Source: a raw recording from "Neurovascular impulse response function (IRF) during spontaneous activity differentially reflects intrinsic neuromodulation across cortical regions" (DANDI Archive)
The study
The authors image spontaneous activity across the dorsal cortex of awake, head-fixed mice and ask how population neuronal calcium relates to haemoglobin changes and to release of norepinephrine or acetylcholine. Pupil, whisking and body movement track arousal.

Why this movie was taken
It is one of many resting-state recordings, not chosen for what it shows, and may be uneventful. Female Thy1-jRGECO1a mouse Thy1_207, cranial windows over both hemispheres, anterior up (picture may be rotated or mirrored). Left: neuronal calcium (jRGECO1a). Middle: acetylcholine (GRAB-ACh). Right: total haemoglobin (blood volume, from reflectance). All show the same field as change from each pixel's clip median; brighter is more. Outside the exposed cortex is black. No stimulus. 181 frames, 0-54 s, about 0.3 s apart; acetylcholine and haemoglobin were sampled every 0.6 s, with one frame interpolated between. Ranges: calcium -5.3 to +6.6% dF/F, GRAB -3.0 to +5.6% dF/F, haemoglobin -2.3 to +2.9 uM. Smoothed; fluorescence corrected for haemoglobin absorption, but vessel artefacts can remain; motion and bleaching not corrected. Single cells are not resolved; scale not recorded. In 2 s means, pupil was 18-26% of eye diameter (recording median 26), body movement 4.2-12.6 mV (median 4.5).

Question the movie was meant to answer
How do spontaneous calcium, acetylcholine and blood volume vary over time and across cortex, and does their relation depend on neuromodulation?

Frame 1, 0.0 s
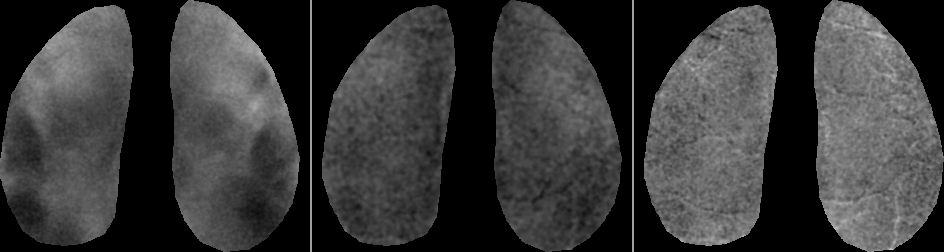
The system is the dorsal cortex of an awake mouse, where excitatory projection neurons expressing jRGECO1a report summed calcium from local spiking and dendritic and axonal activity. Basal forebrain cholinergic axons release acetylcholine across the same tissue, which GRAB-ACh senses outside cells. Arterioles dilate or constrict in response to neurons, astrocytes and neuromodulators, and total haemoglobin follows the resulting blood volume, in other work lagging calcium by about a second. With no stimulus, the experiment asks whether this coupling shifts with neuromodulatory state; pupil size at or below the recording median suggests generally modest arousal in this clip, although the mouse does move at times.

At the start, cortical activity is regionally uneven and roughly mirrored between hemispheres. Calcium is near or slightly above its median in anterior and anterolateral cortex, probably motor and somatosensory areas, and well below it in posterolateral patches, probably lateral visual or auditory areas. This symmetry fits callosal or shared subcortical drive. Acetylcholine sits near or a little below its median, slightly higher anterolaterally in the close-up, so no strong cholinergic surge is under way. Blood volume is close to its median and nearly uniform in the parenchyma; surface vessels stand out, but movement could also produce these lines. One frame cannot reveal coupling or delay.

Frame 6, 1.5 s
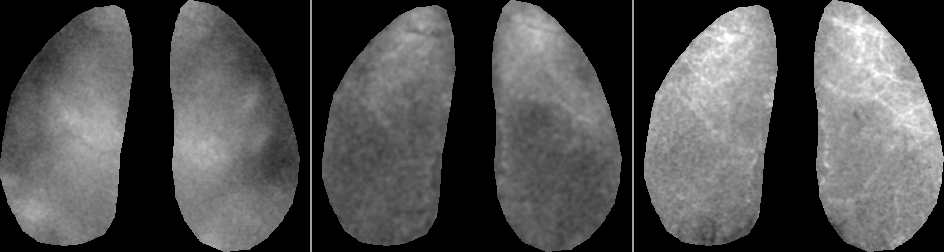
Neurons across both hemispheres fire in a brief, largely mirrored sequence. Calcium surges in lateral and posterolateral cortex by 0.3 s, and the posterior activity drops below its median by 0.6 s. Anterior and lateral activity, probably motor and somatosensory, persists to 0.9 s. By 1.5 s these lateral areas fall quiet while medial cortex, perhaps retrosplenial or parietal, is modestly active. Callosal, thalamic or movement-related input could synchronise the hemispheres; frames 0.3 s apart cannot separate a travelling wave from areas activated in turn.

Blood volume builds from about 0.6 s in anterior and anterolateral cortex, spreading into parenchyma by 1.5 s, where calcium had been high and has now fallen. This order suits arteriolar dilation lagging neuronal activity, but the posterior burst has no comparably strong blood response yet. Acetylcholine stays at or below its median through the sample at 1.2 s; the slight anterior rise at 1.5 s is interpolated, so release may be starting but its onset is not measured. Where GRAB overlies rising blood volume, overcorrection for haemoglobin absorption could also lift it.

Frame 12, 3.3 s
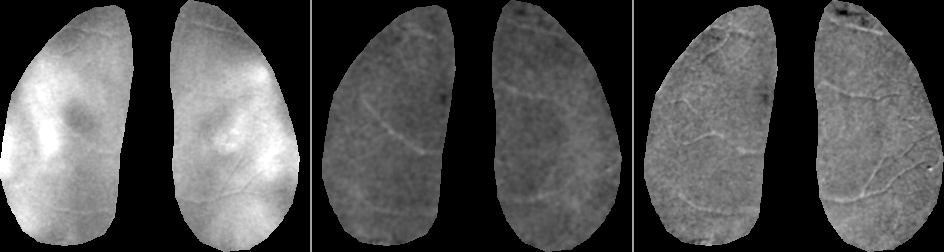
Cortical neurons pass through a lull while the anterior vessels reach their fullest, then fire together across both hemispheres. Calcium is low across much of the cortex at 1.8-2.4 s, with a bilateral posterior trough, probably visual, at 2.1 s. Lateral patches flicker, then strengthen by 3.0 s while a paired central trough, perhaps somatosensory, deepens. By 3.3 s nearly all areas are active, laterally most, and the trough has largely filled. Shared thalamic or callosal drive could recruit the hemispheres together; the paired troughs suggest synchronous pauses in firing.

Acetylcholine peaks at the anterior pole at 1.8 s, about 3 and 5% dF/F medially in the two hemispheres, and has mostly subsided by 3.0 s while still slightly above its median, so no fresh cholinergic rise precedes the calcium surge. That peak is more focal than the blood-volume rise, so overcorrection for haemoglobin absorption alone is a less likely cause. Anterolateral blood volume peaks at 1.8 s, about 2.2 uM above its median and roughly a second after firing there, fitting delayed dilation. It relaxes to about 0.6 uM by 3.0 s; any response to the new surge is still to come. Paired bright and dark vessel edges suggest slight brain movement.

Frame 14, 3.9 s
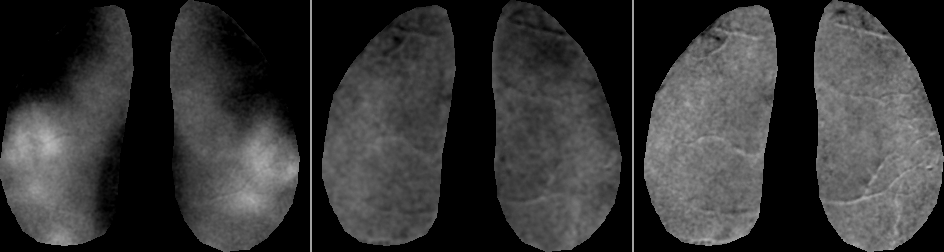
Cortical neurons end the shared surge almost as fast as they began it, and the hemispheres fall quiet together from front to back. At 3.6 s calcium is already dropping at the anterior pole and anterolateral margin, while a paired band lateral to the earlier central trough, probably somatosensory, stays active. By 3.9 s anterior and anterolateral calcium is far below its median and posteromedial cortex, perhaps retrosplenial, is low too; only lateral to posterolateral cortex remains modestly active. Such a rapid, mirrored drop suggests widespread withdrawal of excitation or recruited inhibition, resembling a down-state, though indicator decay blurs the true firing offset.

Acetylcholine stays near or below its median and falls anteriorly by 3.6 s, so no cholinergic rise accompanies the surge; the overlap with quieting neurons could reflect reduced cholinergic drive or residual optical artefact. Blood volume is slightly higher across parenchyma by 3.9 s, perhaps the start of a delayed vascular response, but too small to call yet.

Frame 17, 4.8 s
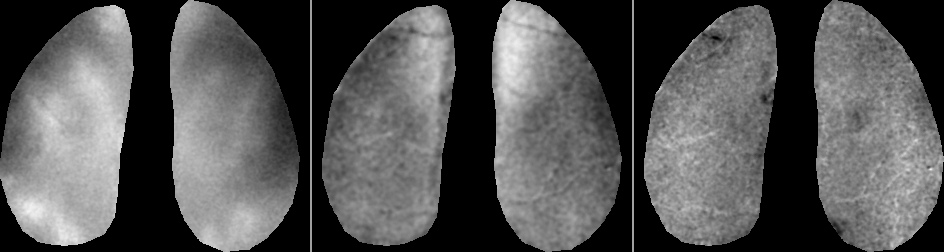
Cortical neurons leave the quiet phase in stages, then become active together over most of both hemispheres. At 4.2 s anterior and anterolateral areas are still deeply suppressed, while posteromedial cortex, perhaps retrosplenial, has recovered and small somatosensory-like patches remain active. The posterolateral poles, probably visual, strengthen by 4.5 s, and by 4.8 s calcium jumps across central and medial cortex, leaving the lateral margins lower. This suggests a rebound from a down-state-like pause, with shared thalamic, callosal or neuromodulatory drive possible.

Acetylcholine now rises sharply in medial frontal cortex of both hemispheres, consistent with release from basal forebrain axons. Neither the broader calcium pattern nor blood volume matches this focus, which argues against optical crosstalk. The rise falls between true samples at about 4.2 and 4.8 s, so its order relative to the calcium rebound is unresolved.

Blood volume stays near its median, so the slight rise noted at 3.9 s has not become a clear vascular response. Sharper vessel edges at 4.2 s suggest brain movement.

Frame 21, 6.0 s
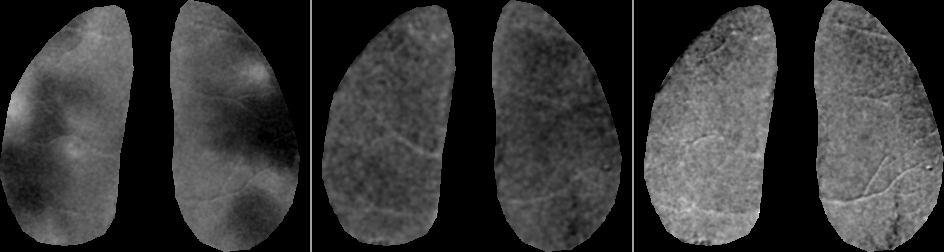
Cortical neurons end the rebound within 0.3 s, then break into regional patterns. Calcium falls to near or slightly below its median almost everywhere by 5.1-5.4 s. At 5.7 s anterolateral cortex is deeply suppressed in both hemispheres while posterolateral areas, probably visual, stay modestly active. By 6.0 s this partly reverses, as small anterolateral patches fire and paired lateral and posterolateral troughs appear. In one hemisphere, an arc of activity around a quiet centre gives way to a small focus farther back without a clear mirror partner, suggesting local or one-sided somatosensory drive on top of the shared fluctuations.

The medial frontal acetylcholine rise fades by 5.4 s, and by 6.0 s GRAB-ACh is below its median across the cortex, consistent with release subsiding and acetylcholinesterase clearing transmitter. Calcium keeps switching regionally, so these swings do not need rising acetylcholine.

Blood volume rises slightly by 5.4 s, perhaps a delayed response to the rebound, then slips anterolaterally. Vessel edges sharpening across signals suggest movement, so the coupling remains uncertain.

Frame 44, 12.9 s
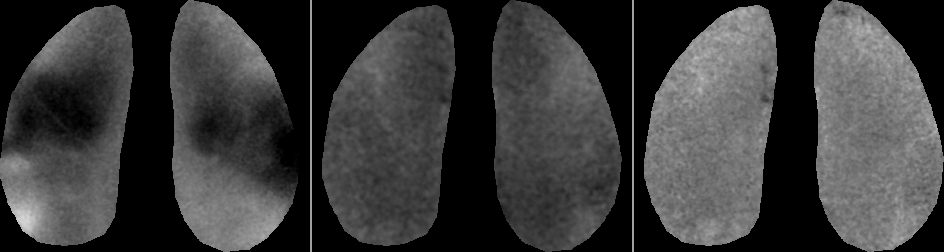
Cortical neurons keep switching between mirrored regional states, ending with a deep bilateral pause. At 7.2 s calcium is moderate across most cortex, with paired posterior foci, probably visual. At 8.4 and 9.6 s the lateral margins, perhaps secondary somatosensory or auditory cortex, are strongly active in both hemispheres beside an anterolateral trough; by 9.6 s medial frontal cortex is also active. At 11.7 s a lateral patch is active mainly in one hemisphere. At 12.6 s posteromedial cortex, probably retrosplenial, is silent on both sides, and by 12.9 s the silence has moved to central and lateral cortex, probably somatosensory, while posterior cortex is active. This suggests regional loss of excitation or recruited inhibition rather than a cortex-wide down-state.

Acetylcholine rises in medial frontal cortex at 7.2 s and again at 11.4 s (each about 1.8% dF/F), both times with central and posteromedial neurons active, echoing the earlier brief release. It is low at 8.4-9.6 s and during the final pause.

Frontal vessels fill from 9.6 s: fine branches, probably pial arterioles, and the surrounding anterolateral parenchyma reach about 1.6 uM above median at 10.2 s, just after frontal and lateral firing at 9.3-9.6 s, and drop below it by 11.4 s. This fits functional hyperaemia, although blood volume also rises more weakly elsewhere and large vessels flip from dark to bright in both GRAB and haemoglobin, so brain movement probably contributes.

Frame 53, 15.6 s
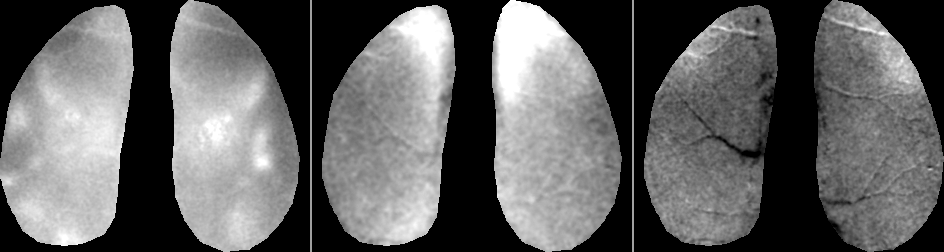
Neurons leave the regional pause and, after a focal episode, become active across most of the cortex as acetylcholine surges. Central calcium recovers by 13.2 s, while lateral cortex in one hemisphere stays silent longer. Paired anterolateral foci, perhaps orofacial sensorimotor cortex, are strongly active at 14.4 s, weaken at 14.7 s and return at 15.0 s. By 15.6 s they are gone and calcium is high centrally and medially.

GRAB-ACh jumps from near or below its median at 15.0 s to well above it everywhere at 15.6 s, most in medial frontal cortex (about 5% dF/F), whereas calcium is strongest centrally and blood volume does not rise. This mismatch disfavours crosstalk or an absorption artefact and suggests broad basal forebrain release, probably with arousal or movement. Whether it led the calcium rise is unresolved.

Anterolateral blood volume is already raised at 13.2 s and builds further over the active foci to 15.6 s, consistent with local functional hyperaemia; weaker GRAB there could be overcorrected absorption. The abrupt parenchymal dip and dark vessels at 15.6 s could reflect brain movement, so constriction cannot be inferred.

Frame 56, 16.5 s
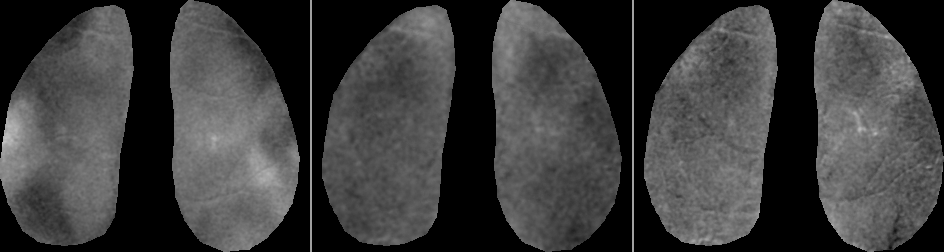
Neurons drop out of the widespread active state in about 0.3 s, and regional activity replaces it. By 15.9 s a posterolateral trough, probably visual, has opened in one hemisphere; in the other, a focus in central cortex, probably somatosensory, is strong at 15.6-15.9 s and then shrinks. Lateral cortex of the first hemisphere fires strongly at 16.2 s, and by 16.5 s both anterolateral margins are quiet.

A small branched vessel, probably a pial arteriole, is filled directly over the central focus by 16.2 s, about 0.6 s after the focus was strongest, and still stands out at 16.5 s as the calcium fades. This fits local dilation following firing within a second. Anterolateral blood volume also outlasts its earlier calcium foci, then subsides by 16.5 s.

GRAB-ACh falls steeply, to near its median over most cortex by 16.2 s and below it over most by 16.5 s, leaving a medial frontal remnant. Hydrolysis and sensor unbinding could account for so quick a fall. Dark vessels fade alongside it, so movement may have added to the cortex-wide part of the jump, and the medial frontal component is the stronger evidence for release.

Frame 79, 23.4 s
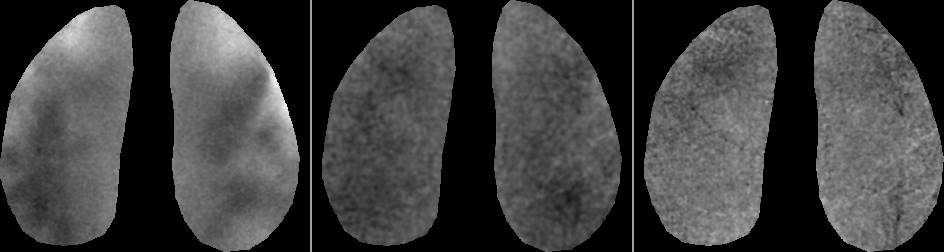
Neurons move from regional switching through a sharp bilateral burst into two widespread active states, then fragment again. A focus in one hemisphere, probably somatosensory, is active at 17.7 s and gone by 18.9 s. At 19.5 s lateral cortex on both sides fires together, the strongest lateral burst so far (about 6% dF/F), and narrows to mirrored bands by 19.8 s. By 21.0 s calcium is high through central, medial and posterior cortex while anterolateral margins lag. Paired troughs reopen by 22.2 s, central and medial neurons surge again at 22.5 s, and by 23.4 s activity has shifted to frontal cortex and one anterolateral margin.

GRAB-ACh rises with both states, at 21.0 and 22.8 s, strongest in medial frontal cortex (about 4 and 3.5% dF/F), and returns to its median there in between. This repeats the 4.8 and 15.6 s pairing, strengthening the case for brief basal forebrain release, perhaps with arousal: the pupil averaged 25% over 16-18 s, soon after the 15.6 s rise. A broader rise at 18.6 s coincides with raised blood volume and is less secure.

Blood volume rises broadly at 18.6 s over subdued neurons. After the 19.5 s burst, lateral cortex fills locally in both hemispheres, by about 0.5 uM more than the rest at 20.4-21.0 s and with clear branching vessels in one, consistent with dilation about a second behind firing. Large vessels switch polarity, so movement still confounds weaker changes.

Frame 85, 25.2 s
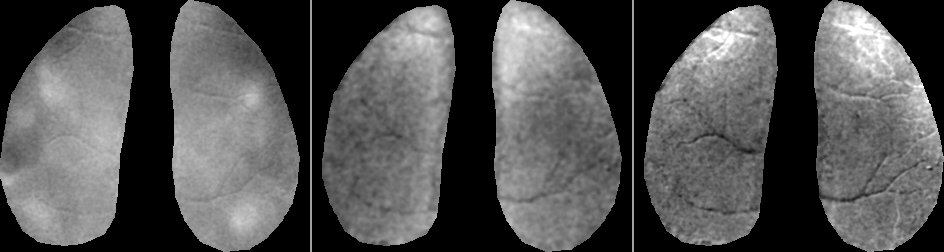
Frontal and anterolateral neurons, probably motor and orofacial sensorimotor cortex, fire in repeated mirrored bursts, and the frontal vessels then fill. Calcium is high there at 23.7 s beside paired central troughs, drops at 24.0 s and returns by 24.3 s. Activity spreads to lateral margins and posterior poles by 24.9 s, more strongly in one hemisphere. By 25.2 s the margins are quiet, paired anterolateral and posterior foci remain, and central and medial calcium is moderate.

Frontal blood volume reverses from low at 24.0 s to just rising at 24.6 s and clearly raised at 25.2 s, about 1 uM above the rest of the cortex, with fine branching vessels, probably pial arterioles, filling in both hemispheres. It persists as frontal calcium falls, fitting dilation roughly a second behind firing. Large posterior vessels flip polarity, so movement may contribute.

GRAB-ACh rises between samples at 24.6 and 25.2 s, strongest medially and frontally, after the bursts had begun. It extends along the midline beyond the blood-volume rise, supporting another brief cholinergic release, although overcorrected absorption could add to the frontal part.

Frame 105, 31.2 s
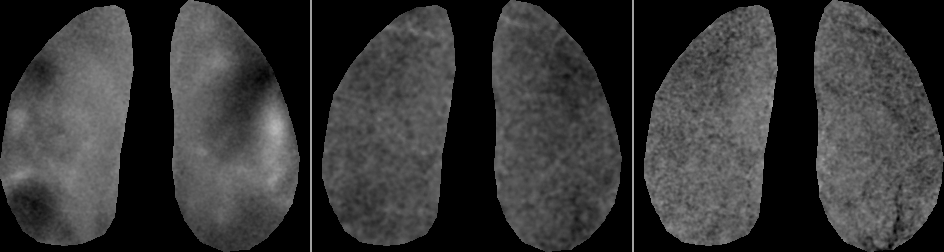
Cortical neurons keep reassigning activity among regions, with hemispheres alternately mirrored and lopsided. At 26.1 s the lateral margins fire, one far more strongly, around paired central troughs, probably somatosensory; at 26.4 s mirrored sensorimotor patches fire strongly on both sides. At 28.2 s the hemisphere opposite the stronger margin has an intense elongated focus, perhaps in barrel cortex, while its lateral counterpart is quiet; this suggests one-sided sensory or local recurrent drive. By 29.1 s anterolateral margins and posterolateral poles are active on both sides, but by 30.3 s posterior cortex, probably visual and retrosplenial, is deeply suppressed bilaterally. That mirrored silence breaks up by 31.2 s into one posterolateral trough and an opposite anterolateral-to-central trough beside an active margin.

GRAB-ACh loses its midline rise by 26.1 s and is low during the 28.2 s focus, so strong local firing needs no concurrent cholinergic rise. It rises broadly at 30.0 s, most in medial frontal cortex (about 2.8% dF/F), just after central and medial activity at 29.7 s; blood volume is up everywhere at the same sample, so only the medial frontal excess supports release.

Frontal vessels empty from raised at 25.2 s to below median by 28.2 s, consistent with relaxation after the bursts. Tissue over the intense 28.2 s focus gains a small local excess, about 0.5 uM by 29.4 s and nearly gone by 30.6 s, fitting delayed dilation. The broad rise at 30.0-30.6 s and fall by 31.2 s may be systemic or movement-related.

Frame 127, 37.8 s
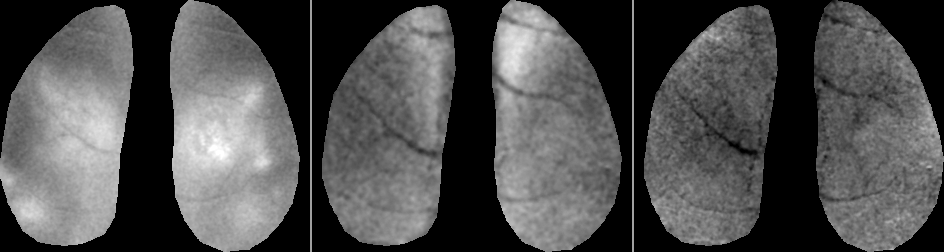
Cortical neurons alternate between lateral and central-medial activity, and acetylcholine tends to accompany the latter. Central and medial neurons surge at 32.1 s. The lateral margins fire on both sides at 33.3 s, one far more strongly, beside a central trough that is deep and paired by 33.9 s. By 34.5 s this reverses: central and medial neurons are active and lateral cortex is quiet. Lateral patches return at 36.6 s, firing is widespread at 37.2 s, and central-medial activity follows at 37.8 s. Competing thalamocortical or inhibitory networks could produce this exchange.

GRAB-ACh is raised in medial frontal cortex at 32.4, 34.8 and 37.8 s, each time during or just after central-medial firing, but low during both lateral bursts. At 37.8 s its peak overlies subdued frontal neurons, which disfavours calcium crosstalk and supports basal forebrain release; imperfect absorption correction and movement may still shape the signal, as dark vessels cross all three maps.

Blood volume is slightly raised at 32.4 s, then low with dark branching vessels by 36.6 s. Constriction, systemic change or movement could explain this. The stronger lateral margin already held slightly more blood before the 33.3 s burst and gains little after it, whereas the active lateral patch of 36.6-37.2 s gains about 0.5 uM over the rest by 37.8 s, a small local rise consistent with delayed dilation.

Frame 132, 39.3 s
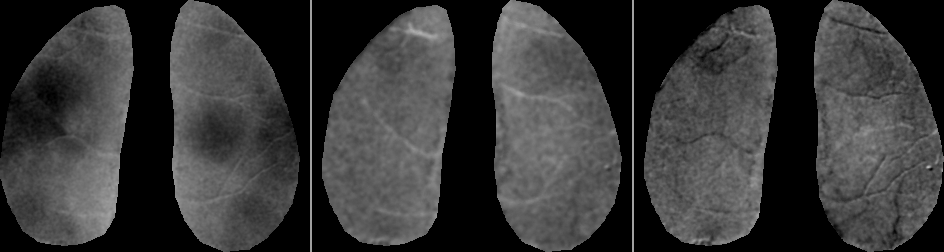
Cortical neurons carry the central-medial active state through to a deep paired pause as acetylcholine peaks and recedes. Posterior neurons, probably visual, fall quiet on both sides at 38.1 s, while central and lateral activity rebounds at 38.4 s. By 39.3 s calcium is far below its median in central to anterolateral cortex of one hemisphere and in a round central patch of the other, where neurons were most active at 37.8 s. Posteromedial cortex is spared, so this suggests regional withdrawal of excitation or recruited inhibition.

GRAB-ACh climbs to one of its strongest peaks at 38.4 s, about 5% dF/F in medial frontal cortex, and is still clearly raised there at 39.0 s (about 1.8%), so the pause opens while acetylcholine is receding rather than after it has cleared. Blood volume rises across the parenchyma at 38.4 s but lacks that frontal focus, supporting brief basal forebrain release there. The broader GRAB rise is less secure: blood volume rises and falls with it unusually quickly and vessels change polarity, so movement or imperfect absorption correction may contribute.

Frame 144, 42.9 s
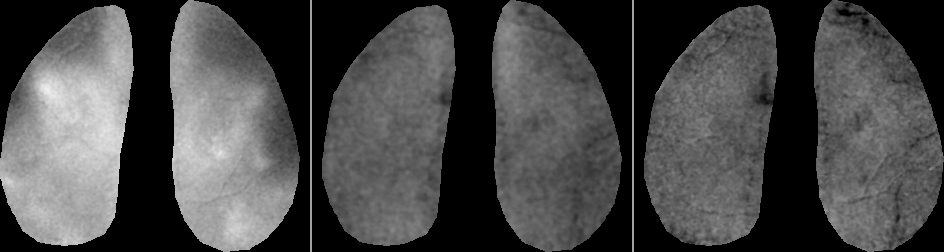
Neurons rebound from the paired pause within about 0.6 s, fire regionally, then return to a widespread active state after one hemisphere briefly falls silent. At 39.9 s one hemisphere's silent central to anterolateral cortex, probably somatosensory, is strongly active, while a smaller trough persists opposite. By 40.5 s activity has moved to a lateral-to-central band there, with weaker opposite foci and paired anterolateral troughs; at 40.8 s central cortex is active on both sides. Most neurons quiet by 41.1 s; lateral margins then fire, and at 42.3 s a focus returns beside troughs. At 42.6 s nearly all of one hemisphere is silent while lateral and posterior cortex opposite fires, the largest mismatch between hemispheres so far, suggesting a one-sided pause superimposed on shared drive. By 42.9 s calcium is high through central, medial and posterior cortex of both but low anterolaterally.

GRAB-ACh is low at 39.9 s and raised in medial frontal cortex at 40.8 s, outlasting frontal calcium and fading by 41.4 s, consistent with another brief cholinergic release. It is below its median across the cortex at 42.6 s, and 42.9 s falls between samples, so whether acetylcholine rises with the new widespread state cannot be read yet.

Blood volume recovers from low at 40.5 s to slightly raised by 41.4-41.7 s, then dips again at 42.6 s. Delayed dilation is possible, but the recovery is broad and not confined to the intense band, so systemic change or movement could explain it.

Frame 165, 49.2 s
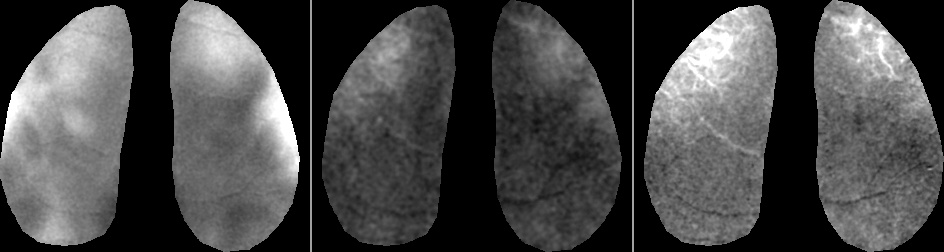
The widespread active state surges again with a large acetylcholine rise, then frontal and lateral neurons take over and frontal vessels fill strongly in both hemispheres. Calcium is moderate at 43.2-43.8 s, then jumps across about 90% of the cortex at 44.1-44.4 s, one of the strongest surges so far, and has mostly subsided by 44.7 s. Anterolateral neurons, probably motor and orofacial sensorimotor, fire at 46.2 s beside paired posterior silences, probably visual. Frontal calcium is high by 47.7-48.0 s around mirrored central and posterior troughs, and at 49.2 s frontal and lateral activity persists as those troughs largely fill.

GRAB-ACh rises in medial frontal cortex at 43.2 s and, without returning to baseline, peaks there at 44.4 s (about 4.7% dF/F) while blood volume falls below its median, which disfavours an absorption artefact and supports basal forebrain release across both active states. The pupil averages 26% over 44-46 s, its widest so far, consistent with a shared arousal event.

Frontal blood volume, low at 45.0-46.2 s, recovers modestly at 46.8-47.4 s, dips at 48.0 s and is sharply raised at 49.2 s along fine branching vessels, probably pial arterioles. As at 25.2 s, this local, bilateral filling fits dilation about a second or more after firing. Strongly active lateral cortex in one hemisphere shows no comparable filling yet. At 49.2 s GRAB is low except over the filling territory, suggesting overcorrected absorption; this hyperaemia shows no concurrent cholinergic surge.

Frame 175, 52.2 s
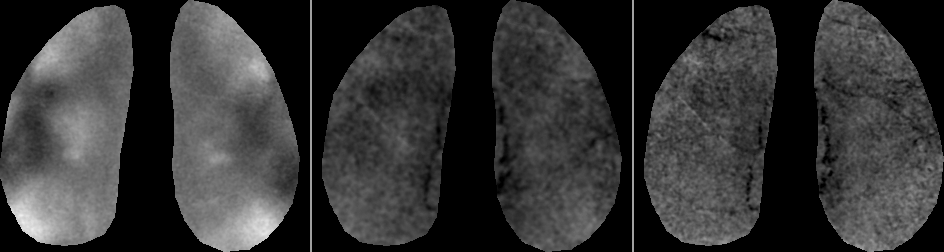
Frontal vessels complete their filling and relax while neurons below them switch from active to silent. Blood volume peaks at 49.8-50.1 s, nearly 3 uM above its median anterolaterally, spreading from branching pial vessels into frontal parenchyma, more strongly in one hemisphere, although frontal calcium is already fading. It subsides through 50.7-51.3 s to about 0.5-0.7 uM by 51.6 s. This rise and fall of about 3 s supports delayed functional hyperaemia. Lateral cortex that fired at 49.2-49.8 s also gains a smaller local filling. The further drop at 52.2 s comes with dark midline edges shared with GRAB, so movement probably contributes.

Neurons fire in lateral foci on both sides at 49.8 s, then moderately across most cortex at 50.1 s. Anterolateral cortex is deeply quiet by 51.3 s, yet rebounds within 0.3 s as paired foci alongside small mirrored central ones. By 52.2 s posterolateral poles, probably visual, are active around paired lateral troughs, suggesting shared drive with regional inhibition.

GRAB-ACh peaks in medial frontal cortex at 50.4 s (about 3 and 4% dF/F in the two hemispheres), just after the widespread calcium at 50.1 s, and fades by 51.6 s. This peak lies medial to the strongest hyperaemia, supporting another cholinergic release, but bright vessels and overlapping blood volume make some overcorrected absorption hard to exclude.

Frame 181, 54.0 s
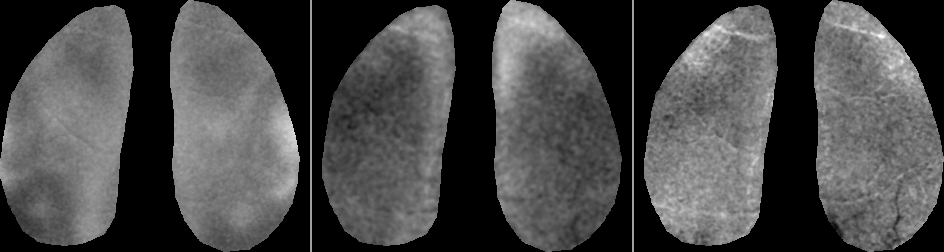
Posterior and somatosensory-like neurons exchange activity rapidly, ending in a large mirrored surge followed by medial frontal acetylcholine. At 52.5 s lateral-to-central bands fire where the paired troughs had been, while the posterior poles fall silent. By 52.8 s this reverses, and at 53.1 s most of the cortex is quiet except for paired anterolateral foci. Posterior and posteromedial neurons, probably visual and retrosplenial, then surge together at 53.4 s; activity evens out forward by 53.7 s and is near its median by 54.0 s, except for a posterolateral trough in one hemisphere and an active lateral margin opposite. Shared thalamic or callosal drive with alternating inhibition is plausible.

GRAB-ACh is raised over posterior cortex at 53.4 s, matching the calcium surge there, so local release and crosstalk from the neuronal signal cannot be told apart. It then rises along medial frontal cortex between samples at 53.4 and 54.0 s, after the surge began. Calcium and blood volume lack this frontal pattern, supporting another brief cholinergic release.

Anterolateral blood volume builds on both sides from 52.8 s, before the 53.1 s burst, so it probably reflects earlier foci there. The clip ends too soon to judge the posterior vascular response, and changing vessel edges suggest movement.

